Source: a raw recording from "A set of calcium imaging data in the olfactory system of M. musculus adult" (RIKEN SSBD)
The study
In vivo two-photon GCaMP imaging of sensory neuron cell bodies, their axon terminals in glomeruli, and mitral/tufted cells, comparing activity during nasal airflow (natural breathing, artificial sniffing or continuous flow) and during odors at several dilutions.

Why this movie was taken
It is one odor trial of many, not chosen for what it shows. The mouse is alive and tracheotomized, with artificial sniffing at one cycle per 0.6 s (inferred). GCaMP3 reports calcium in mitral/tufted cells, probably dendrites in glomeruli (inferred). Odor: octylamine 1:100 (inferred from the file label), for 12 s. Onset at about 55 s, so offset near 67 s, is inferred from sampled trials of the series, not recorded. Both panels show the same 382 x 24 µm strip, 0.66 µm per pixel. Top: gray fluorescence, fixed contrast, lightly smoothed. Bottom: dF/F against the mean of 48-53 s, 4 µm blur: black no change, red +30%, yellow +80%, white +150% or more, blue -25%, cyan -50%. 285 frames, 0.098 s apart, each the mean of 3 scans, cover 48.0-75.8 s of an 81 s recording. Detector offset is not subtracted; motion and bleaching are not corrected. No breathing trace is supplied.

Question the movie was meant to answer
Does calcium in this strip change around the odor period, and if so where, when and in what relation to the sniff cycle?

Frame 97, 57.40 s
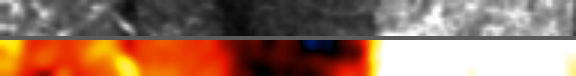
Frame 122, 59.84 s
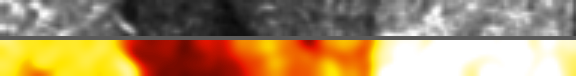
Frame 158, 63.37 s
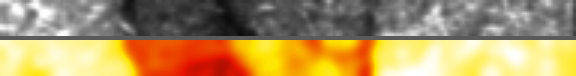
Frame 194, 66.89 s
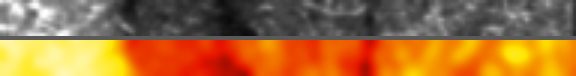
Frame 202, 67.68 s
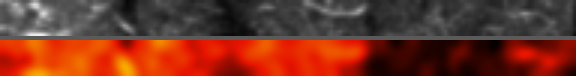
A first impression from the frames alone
The curved process appears slightly suppressed during odor and activated afterwards, opposite in sign to the tufts around it. Seen: at sampled times from 55.93 to 59.06 s a small patch at the curved process stays slightly below its pre-odor mean while surrounding neuropil reaches baseline or above. From about 59.8 to 62.3 s a lower-gain notch and arc remain there inside excited tufts. At 74.1-75.8 s a matching arc is more raised than its surroundings, and the process itself is about twice its pre-odor brightness. The notes call it unresponsive early, then activated; the persistent focal deficit suggests suppression first. Inference: it belongs to a cell with different input from the surrounding glomerulus, inhibited by odor and excited on release.

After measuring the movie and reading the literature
A nerve branch fades during odor, flares afterwards
In the smell center of one live mouse, a thin nerve-cell branch stood out less from its surroundings during octylamine and flared for about two seconds when the odor ended, in three of three recordings of the same spot, although a clear, local drop in its own brightness was seen in only one of the three.

The limits come first. No control odor, air trial or z-stack was available, so odor specificity, cell identity, the source of inhibition and axial motion are untested. A clear focal drop of absolute fluorescence occurs in one of three trials. What repeats in three of three is a loss of contrast against the surround during odor and a peak just after it.

A thin curved process crosses the top of the third glomerulus and is one of its brightest structures before odor. In the main trial its left limb loses about 14% of its fluorescence at 55.6-57.4 s while its surround is flat, below every one-sniff baseline window. The middle falls 5% and the right end rises 9%, beside the brightest glomerulus. The host glomerulus does not brighten clearly until about 58 s, so brighter neuropil cannot make this dip. In the other two trials the neuropil rises sooner; their absolute dips last one sniff, begin near or before the inferred onset, and are shared by other host structures.

Left-limb contrast falls to 0.40, 0.49 and 0.46 at 57.5-59.1 s and reaches 2.3-2.7 at 68-70 s. Whole-process suppression is weak in trial 3, which lies about 2 pixels off. Later in the odor the sign depends on how much neuropil is subtracted. A survey of 22-24 bright structures per trial puts the process among the lowest three in each, and finds one more structure, in the leftmost glomerulus, that fades and flares alike in all three, weakly in trial 3.

Two points change the first reading. Recovery begins during the odor: contrast is back at baseline at 63-65 s and above it at 66.9 s. And the lasting brightness after 70 s is mostly shared. The specific part is the peak at 68.3-68.7 s, when the surround dips.

Bleaching, detector gain, frame averaging and display scaling do not explain the time course. Brief host-wide inhibition or a small focus change may add to the onset dip, since host contrast also falls at 55.6-57.4 s.

The best reading is a tonically active neurite, inhibited by odor and excited at its end. Its contrast opposes the right-hand glomerulus during odor, also after detrending, but moment-to-moment changes agree less well, so lateral inhibition is only a lead. Reduced glutamate input is as likely (PMC8059884). Inhibited cells with rebound are known near glomeruli (PMC3578271), and sister cells of opposite sign are known (PMC5890244). What remains new is a neurite-level example. The likely source paper was not readable.

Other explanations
1. Neuropil displacement (process constant, surround brightens). Against: main-trial absolute drop before the surround rises. For: explains much of the mid-odor arc at weights at or below about 0.8, and may explain trials 2 and 3 entirely. About 20% as the whole account of the deficit; it cannot explain the off-peak.

2. Axial movement. Against: other glomeruli keep or gain pattern contrast, in-plane shift is below 0.5 px within the main trial, and recovery is gradual mid-odor. For: host contrast also falls briefly at onset. Not directly testable. About 8%.

3. Brief inhibition of the whole host glomerulus rather than of this process. For: host slope 0.69-0.90 at 55.6-57.4 s; host patches below baseline in trials 2 and 3. Against: the process stays low after the host recovers. About 15% for the earliest dip alone.

4. Bleaching. Against: flat main baseline and later gain. Trial 3 has a slight fall (-0.0012 per s). Under 2%.

5. Detector gain drop from the bright right-hand glomerulus. Against: flat flank, larger effect on the farther limb, and the same pattern in the leftmost glomerulus. About 2%.

6. Cell belonging to the second glomerulus from the left. For: overall r 0.70, 0.68, 0.78. Against: post-odor r -0.14, -0.09, -0.06. About 10%.

7. Suppressed sensory (glutamate) input with offset rebound instead of bulbar inhibition: not separable here. About 25%.

8. Interneuron neurite: label not documented. About 15%.

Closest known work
Nearest: PMC3578271 (opened, passages). Mouse juxtaglomerular cells in vivo: INHIBITED cells lower calcium at odor onset, 7 of 7 tested were tonically active, 4 of 7 fired a rebound above baseline after odor; separate OFF cells. Same: inhibition then off-excitation in the glomerular layer. Differs: cell bodies and synthetic dyes. Left as new: one neurite seen against its excited glomerulus, with recovery starting before odor ends.

PMC5890244 (opened, passages): sister mitral/tufted cells of one glomerulus respond with opposite signs to one odor. Differs: electrical recording in awake mice, no dendrite imaging.

PMC8059884 (opened, passages): glutamate imaging on mitral/tufted dendrites, with excitatory and weak suppressive signals on different lateral dendrites in one field; calcium suppression nearly always accompanied by glutamate suppression, which weighs against assuming lateral inhibition.

PMC13116878 and PMC6397951 (opened, passages): inhibited glomeruli mentioned; slow or post-offset glomerular peaks. Not neurite-level.

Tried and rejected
Pre-odor ridge mask: missed the left limb, so it showed no absolute drop; replaced by an independent-trial mask.
Neuropil weights 0.6-1.1: mid-odor sign depends on weight; the main-trial onset dip and the off-peak in all trials survive every weight.
Survey of all bright structures: the pattern is not unique; a second structure shares it, and absolute dips in trials 2 and 3 are not focal.
Neighbor-glomerulus link: survives detrending during odor, weak on change-on-change.
Membership of the second glomerulus: post-odor correlation about zero or slightly negative.
Sniff phase of the residual: amplitude too small and phase unstable during odor.
Could processing make it? Each frame averages 3 scans with light smoothing, which blurs in time by about 0.1 s and cannot create changes lasting seconds. The 4 µm blur and color of the lower panel mix process and surround, so measurements used the gray panel; residual smoothing still mixes in neuropil. Fixed contrast clips only 0.03-0.04% high and 0.11-0.12% low pixels; no duplicated frames. The single optical plane could hide axial motion. The excerpt ends at 75.8 s, so the return to baseline is unseen.
PMC4219419 opened, no matching passages.

